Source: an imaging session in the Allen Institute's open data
# Five cells and a drifting eye: layer 2/3 of visual cortex in a mouse that runs past its rewards

For an hour, a mouse watched eight pictures it knew well. Of 98 excitatory neurons recorded in its primary visual cortex, five produced three quarters of the measured activity. Two fired mainly when a particular picture appeared and two when particular pictures vanished. The busiest of all was silenced by every picture, and fired in the blank gaps provided the mouse was running. Most of the others were nearly silent until a film woke them.

One of the five looked wildly unreliable, but was largely following a slow drift of the eye. The mouse looked unreliable too, with a score close to guessing. Yet its cortex signalled picture changes about as strongly on missed trials as on rewarded ones. On half of the misses, the running mouse braked hard and licked just too late.

## The circuit and the experiment

The cells lie 175 µm deep, in layer 2/3 of primary visual cortex (V1). Pyramidal neurons here receive visual input from layer 4 and the thalamus and send their output to other cortical areas. Local inhibition keeps their firing low. One route for lifting it runs through VIP interneurons, which are active during running and inhibit the somatostatin interneurons that inhibit pyramidal cells. That much is established background; no interneurons were recorded here.

The mouse, a female of nearly four months, made the calcium indicator GCaMP6f in its excitatory neurons. It ran head-fixed on a disc while a two-photon microscope imaged one plane 31 times a second. A picture flashed for 250 ms, followed by 500 ms of grey, and repeated until another replaced it. Licking within about 750 ms of a change earned water; licking early postponed the change. The hour held 4,646 flashes, 170 changes and 152 omitted flashes. The mouse had seen these pictures in 21 earlier sessions. Five minutes of grey screen came before and after the task, and the session ended with ten repeats of a 30-second film.

Response sizes below are percentage rises in fluorescence. A "transient" is a peak at least five times the noise, and probably reflects a burst of spikes. An "event" is an inferred moment of calcium entry, which gives finer timing. Bands and bars in the figures are standard errors.

## 1. A few cells carry the familiar pictures

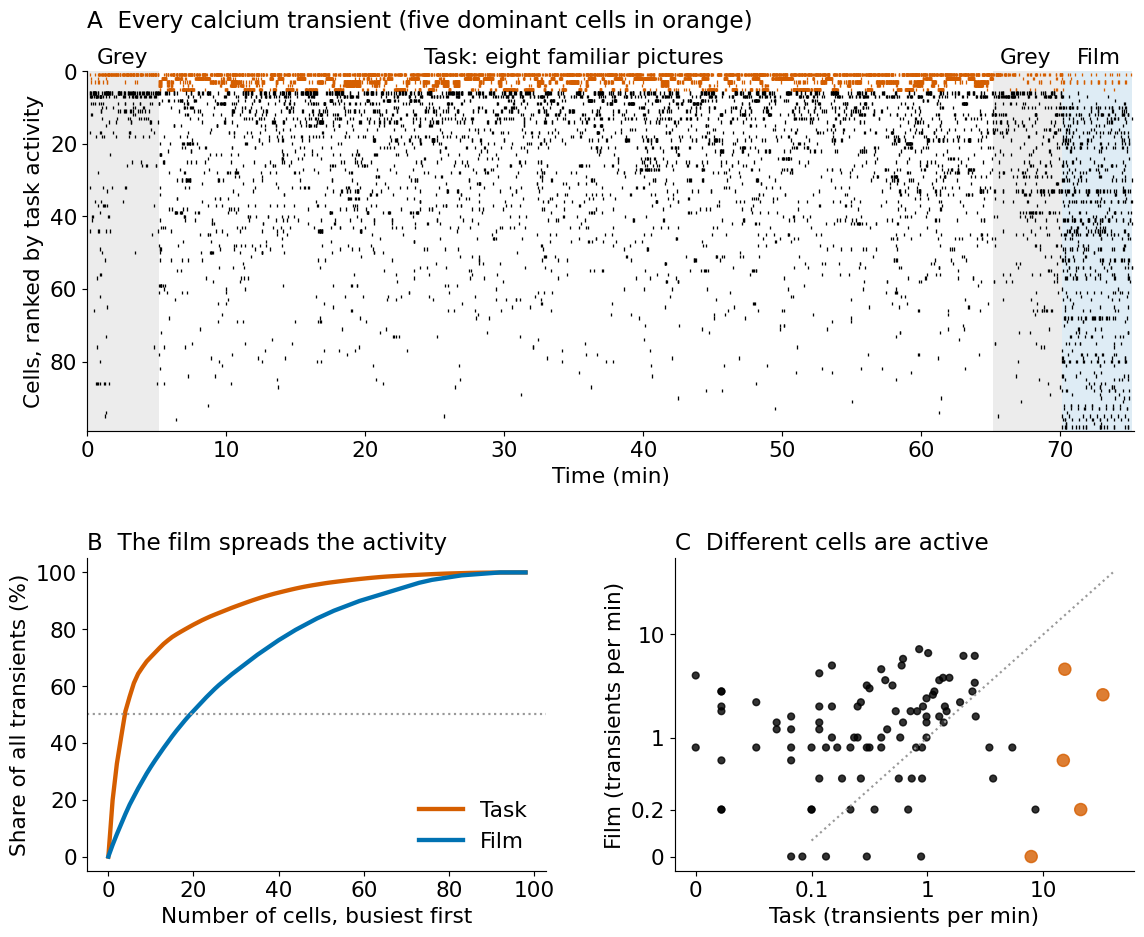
The median cell produced 0.4 transients a minute during the task, and 73 of the 98 produced fewer than one a minute. The five dominant cells produced 8 to 33 a minute (panel A). They supplied 56% of all transients and 76% of their summed size. The same five led in both halves of the hour, and their share of the summed size stayed between 70% and 82% in every five-minute stretch. In an average flash cycle, two cells of the 98 were active.

Single transients were brief, falling to half height in about 0.16 s, and very unequal. The median was a 39% rise, while one in a hundred exceeded 275%.

Forty cells fired more often than chance for some picture, 33 of them for only one and seven for two. But only four of these answered their best picture on more than half of its flashes.

Even so, the population identified the picture on 65% of held-out single flashes, where chance is 12.5%. The five dominant cells alone reached 53%. The other 93 reached 47%, but only 29% from their events alone. The difference may leak in from the neuropil, the surrounding mesh of axons and dendrites, which itself did nearly as well as the whole population.

Other work makes this sparseness plausible. Responsive cells are scarcest near the top of mouse V1 (O'Herron et al., 2020, eNeuro), and familiar pictures drive fewer excitatory cells than new ones in this task (Garrett et al., 2020, eLife). The probable mechanism is selective input combined with a high firing threshold. Imaging exaggerates the effect, since it often detects fewer than 10% of single spikes (Huang et al., 2021, eLife). A "silent" cell here is one that rarely bursts.

## 2. The film hands the activity to other cells

Many quiet cells were capable of much more. The 33 quietest produced 148 transients between them in the whole task hour, and 225 in five minutes of film. Cells that were quiet in the first half of the task stayed quiet in the second, at 0.10 transients a minute, and on the following grey screen, at 0.16. In the film they reached 1.3. In all, 59 cells fired at repeatable moments of the film. Cells are found by their activity, however, so the sample favours quiet cells that woke at some point.

The five dominant cells went the other way, falling from 56% of transients to 5%. The overall rate therefore hardly moved: 1.7 transients per cell per minute in the task and 1.8 in the film. Half of the transients came from four cells in the task, but from 20 in the film (panel B). A cell's rank in one setting said little about its rank in the other (correlation 0.20, panel C), whereas ranks in the two halves of the task agreed closely (0.87).

The pupil was about a fifth wider during the film, so arousal may contribute. In the task's 90 seconds or so of widest pupil, the 93 lesser cells rose from 0.85 to 1.4 transients a minute, against 2.0 in the film. But the quietest cells stayed at 0.15, so arousal does not seem to explain their recruitment. The film raised activity whether the mouse ran or stood still. Resting brightness barely changed between the late task and the film, which argues against a shift of focus.

Dominance thus seems to belong to the match between cell and stimulus. A film offers motion and hundreds of views, so more cells probably meet their trigger feature. Learned suppression of the task pictures could contribute too. It is tempting to read the steady total as inhibition enforcing a fixed budget, but that is a guess, and a weak one: the summed size of inferred events rose 1.7-fold in the film.

## 3. Mostly different cells report a picture's arrival and its departure

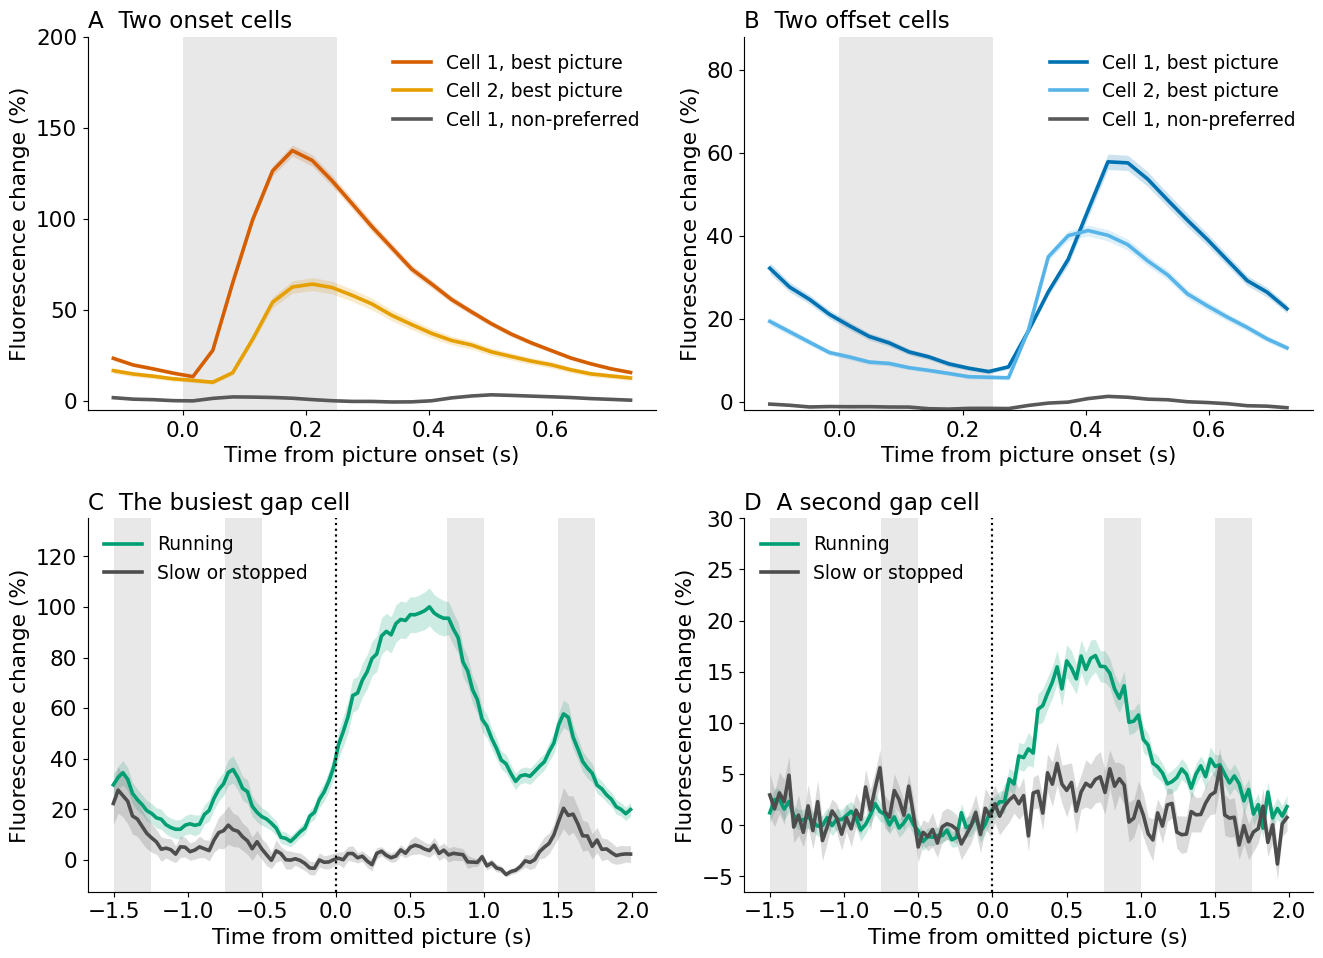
The two dominant onset cells began to respond about 50 and 90 ms after their picture appeared (panel A; grey bands mark pictures). The stronger answered 98% of flashes of one picture, with an average peak near 140%. It answered a second picture weakly at onset but more often after it vanished, on about half of flashes, and almost ignored the other six.

The two offset cells did nothing while their pictures were on the screen. They began to respond about 50 ms after the picture disappeared (panel B). Each preferred its own pair of pictures and answered 54% to 76% of those flashes. They were not keeping time with the rhythm, because on the 88 occasions when a preferred picture was omitted they never produced the response.

The division extended, less sharply, to the weaker cells. Of the 40 with a picture preference, 19 fired mainly during their best picture, 15 mainly after it and six in both periods. The grey interval therefore holds a second, selective report of what was just shown, carried largely by different neurons.

The simplest mechanism needs no memory. When a dark patch returns to grey, that part of the retina sees a brightening, so removing a picture resembles showing its negative. Rebound from picture-specific inhibition would also work. Because every flash lasted 250 ms, a fixed long delay from onset cannot be strictly excluded.

## 4. Gap cells fire when the mouse runs and the screen is blank

Eight cells were suppressed by the pictures, three of them by about 95% or more. The most striking was the busiest cell in the field, which alone supplied 28% of the summed transient size. Within about 100 ms of a picture's onset its event rate collapsed, from 1.6 a second to 0.02. All eight pictures suppressed it. It stayed silent until about 250 ms after the picture ended, then climbed until the next flash cut it off.

It also needed running. Just before a flash, it produced 2.7 events a second when the mouse ran fast and 0.03 when the mouse was slow or stopped. Slow periods in the task coincide with licking, but the dependence also held on the long grey screens, where running raised its rate about tenfold. Brain movement is an unlikely cause, since the pictures switched the cell off while the mouse kept running. Its signal was also over twenty times that of the adjacent neuropil.

When a flash was omitted, this cell kept firing (panel C). It was active in 75 of 91 omissions during running, and in only 2 of 32 when the mouse was slow. Seven cells in all fired more during omissions than during ordinary flash cycles. Four of them accounted for the whole population increase in events, while the rest together fell by 40%.

Is this a signal of surprise? In the busiest cell, probably not. Its event rate levelled off at about the time the picture was due, with no further step, although the slower fluorescence kept rising. Electrical recordings in this task likewise show visual cortical firing ramping through omissions without a break (Nitzan and Buzsáki, 2025, Science Advances). A second gap cell, however, rose sixfold only after the picture had failed to come (panel D). Both overshot their rates on prolonged grey at matched speed, by 2.7 and 4.7 times. Either rebound from inhibition or expectation could produce this. The group was also mixed: one suppressed cell faded during omissions, and one omission cell preferred a slow mouse.

Running did not excite the population generally. It went with more activity in about ten cells, most of them picture-suppressed, and slightly less in 24.

This profile is known from VIP interneurons, which are suppressed by familiar pictures and ramp up between flashes and through omissions. Such ramps are rare in excitatory cells (Garrett et al., 2020). VIP cells and layer 2/3 pyramidal cells are also boosted by running when contrast is low (Millman et al., 2020, eLife). A reasonable guess is that gap cells are the pyramidal neurons most exposed to this pathway: running releases them from inhibition, and each picture restores it. Their excitatory identity rests on the genetic label alone.

## 5. Eye position turns a response on and off

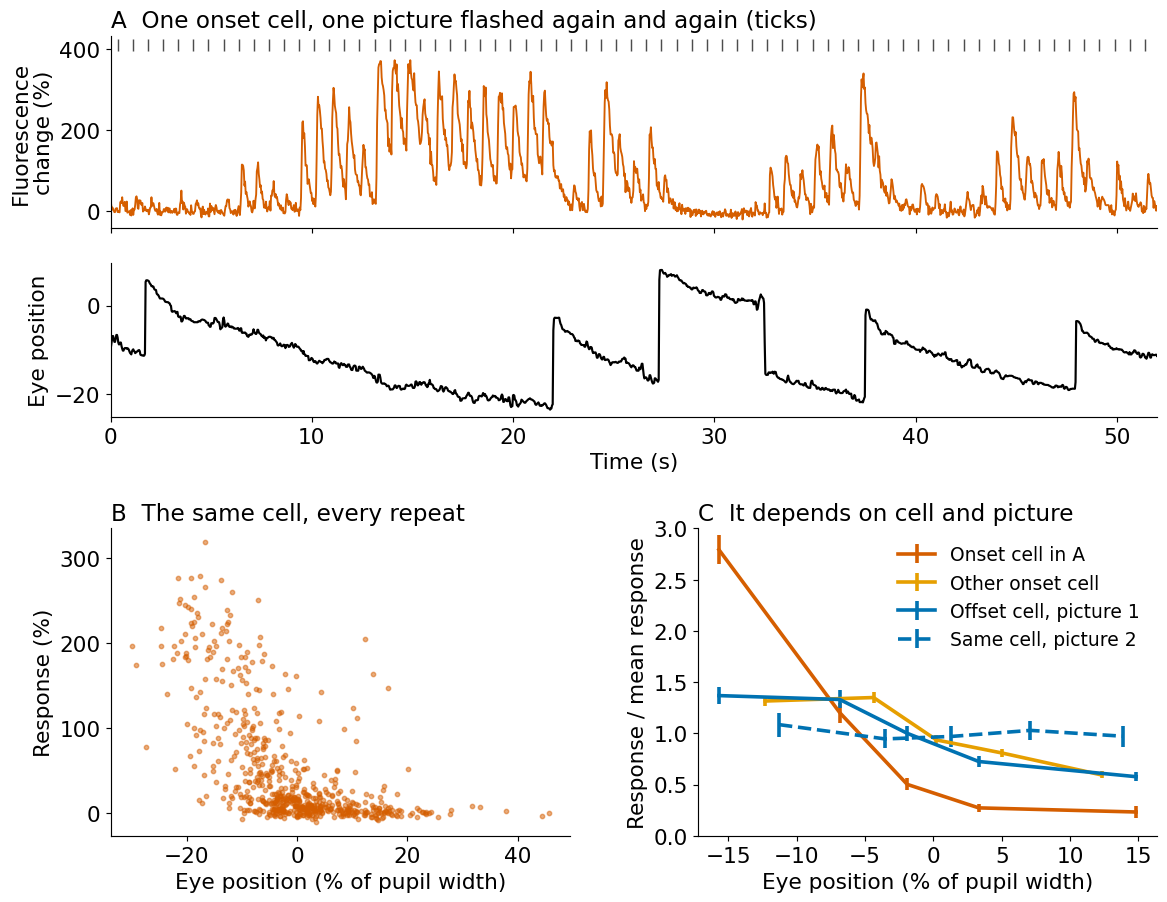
The eye drifted slowly in one direction and jumped about seven times a minute, with 69% of these saccades opposing the drift. The same drift was present during running on the grey screen, so the pictures did not cause it.

The second onset cell answered only 53% of flashes of its picture, and eye position largely decided which ones (panels A and B). With the eye in the fifth of its positions furthest along the drift, the cell responded to 94% of flashes, with a mean size of 139%. In the opposite fifth it responded to 13%, with a mean of 12%. Those positions were separated by about a third of the pupil's width.

Eye position predicted 56% of this cell's flash-to-flash variance in held-out stretches. Running and pupil size together predicted none. Adding brain movement, lick timing and elapsed time to those two brought them to at most 25%.

Saccades provided a natural experiment. Across 13 jumps toward the favourable position, the response rose from 10% to 102%. Across 42 jumps away from it, the response fell from 72% to 44%. So the direction of the jump mattered, which a general suppression or arousal after saccades would not explain.

Other cells were less sensitive (panel C). Eye position predicted 17% of the variance in the strongest onset cell. In one offset cell it predicted 10% for one picture and nothing for the other. That offset cell shared a picture with the eye-sensitive onset cell, and their responses fluctuated together, with a correlation of 0.29. With eye position accounted for, the correlation fell to 0.07. What looked like coupling between two neurons was mostly a shared eye.

The probable mechanism is that drift carries a picture feature into and out of a small receptive field, and the firing threshold sharpens the result. The dependence on picture supports this. However, the three clearest effects all favoured the same direction, so a direct eye-position input remains possible.

Pupil diameter varied by only about 5% during the task, narrowing by a similar amount after rewards. About ten cells tracked it, all with correlations below 0.2.

## 6. Onset responses mark a change, probably by escaping adaptation

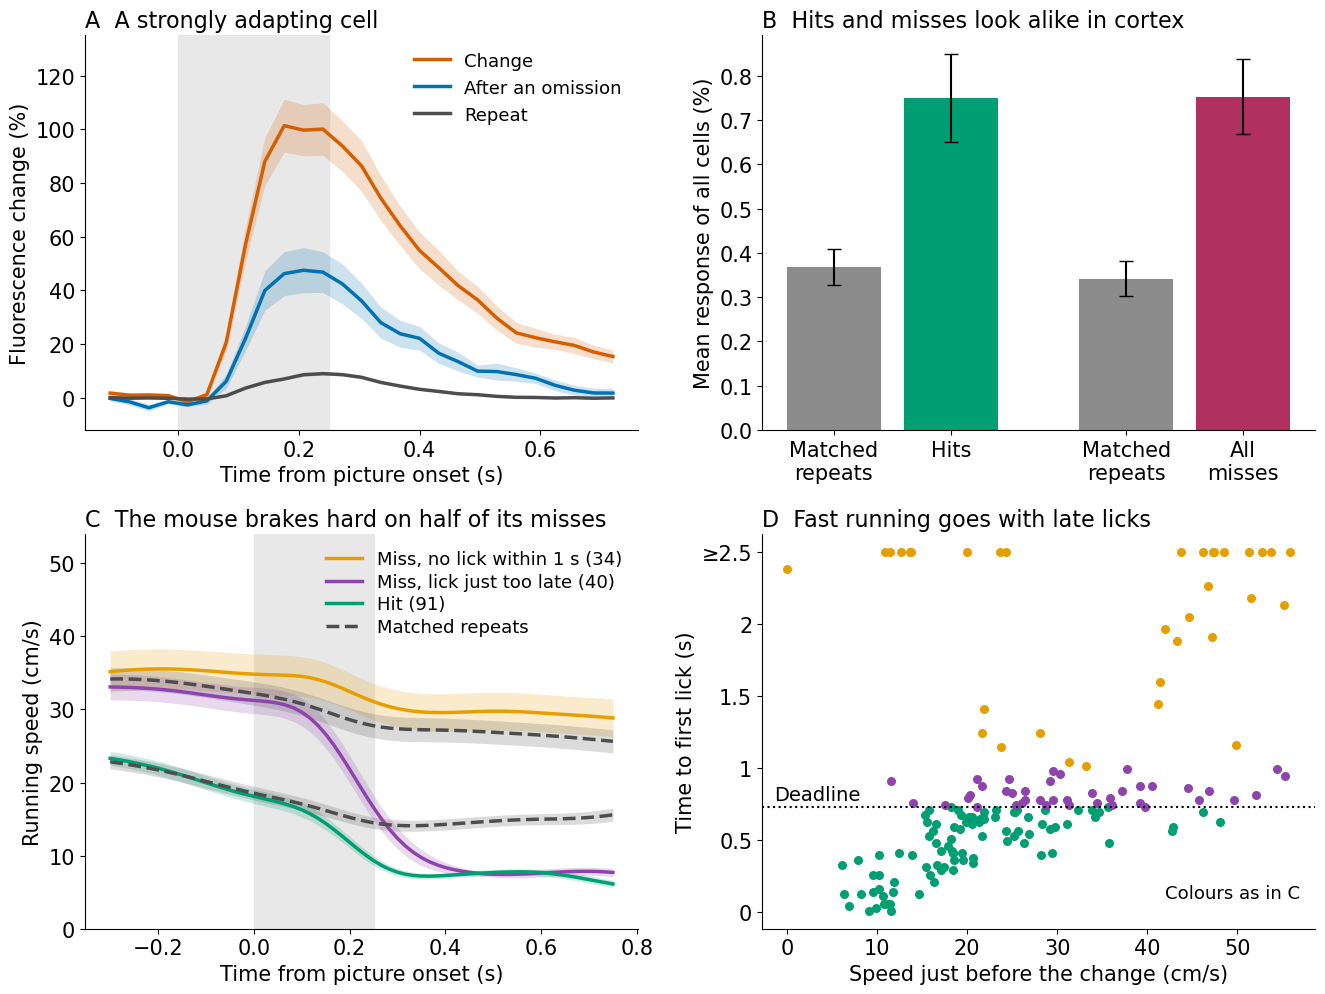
A changed picture evoked 2.3 times the onset response of the same picture repeated, at matched running speed, eye position and pupil size. The difference emerged by about 80 ms. Three cells supplied 69% of the extra response, but the neuropil response also more than tripled and grew for all eight pictures. The signal is evidently more widespread than the few bursting cells suggest.

Cells differed greatly in how much they adapted. The strongest onset cell roughly halved its response after the first flash and then kept answering. Another cell, outside the dominant five, was almost a pure change detector for one picture (panel A). It responded with 90% to the first flash, 17% to the second and 7% to late repeats.

That cell did not actually require a change. After an omission, when the same picture returned following 1.25 s of grey, its response recovered to 42%. This suggests an input that tires with use and recovers over a second or more. Models with depressing synapses can solve this task and resemble the recorded cortex (Hu et al., 2021, PLoS Computational Biology).

A single adaptation rule does not cover every cell, though. The two dominant onset cells showed no significant recovery after omissions. The offset cells had no consistent preference for changes: their four responses ranged from 0.3 to 2.3 times those to matched repeats.

## 7. The change signal is intact when the mouse misses

By the usual score, this mouse barely did the task. It licked in time on 91 of 165 scored changes (55%), and also on 11 of 24 sham trials with no change (46%). It ran for 89% of the hour, in a steady cycle of sprinting, slowing and licking about every five seconds, and it aborted 534 of 728 trials by licking early.

The cells did not share its failures. Their change response was about twice the repeat response on both hits and misses (panel B). On held-out trials, population activity ranked a change above a repeat 75% of the time for hits and 78% for misses.

The legs often reacted too. From about 150 ms after a change, some 70 ms after the cortical signal, the mouse braked harder than it did for repeats. In 40 of the 74 misses it licked within a second, just past the deadline. On these it shed 23 cm/s within 400 ms, against 7 cm/s on matched repeats (panel C). On the other 34 it barely braked (5 against 3 cm/s), although the cortical signal was still present. Counting all licks within a second, it answered 79% of changes and 47% of matched repeats.

Speed at the moment of change predicted the outcome (panel D), whereas pupil size did not. Below 20 cm/s the mouse succeeded on 84% of changes, and above 35 cm/s on 15%. Most of the slow hits could have been luck, since it also licked in time after 69% of matched slow repeats.

The likely account is that this mouse had to slow down before licking. A change arriving late in a sprint found it already preparing to lick. A change arriving earlier often triggered braking, but too late. Speed also marks the animal's readiness to lick, so the limit need not be purely mechanical. Either way, about half of the misses seem to arise after the mouse has detected the change.

## What this session can support

These are observations from one plane in one mouse, and several rest on one to five cells. They show what layer 2/3 neurons can do, and say less about how common each type is. Cells that never became active were probably not counted, so the true population may be sparser still. Nothing was manipulated, and the order of cortical signal and braking does not prove that one caused the other.

Within those limits, much of what looked like noise had an identifiable source. Many quiet cells answered a different stimulus, an erratic cell was following the eye, and an intermittent omission response depended on running.

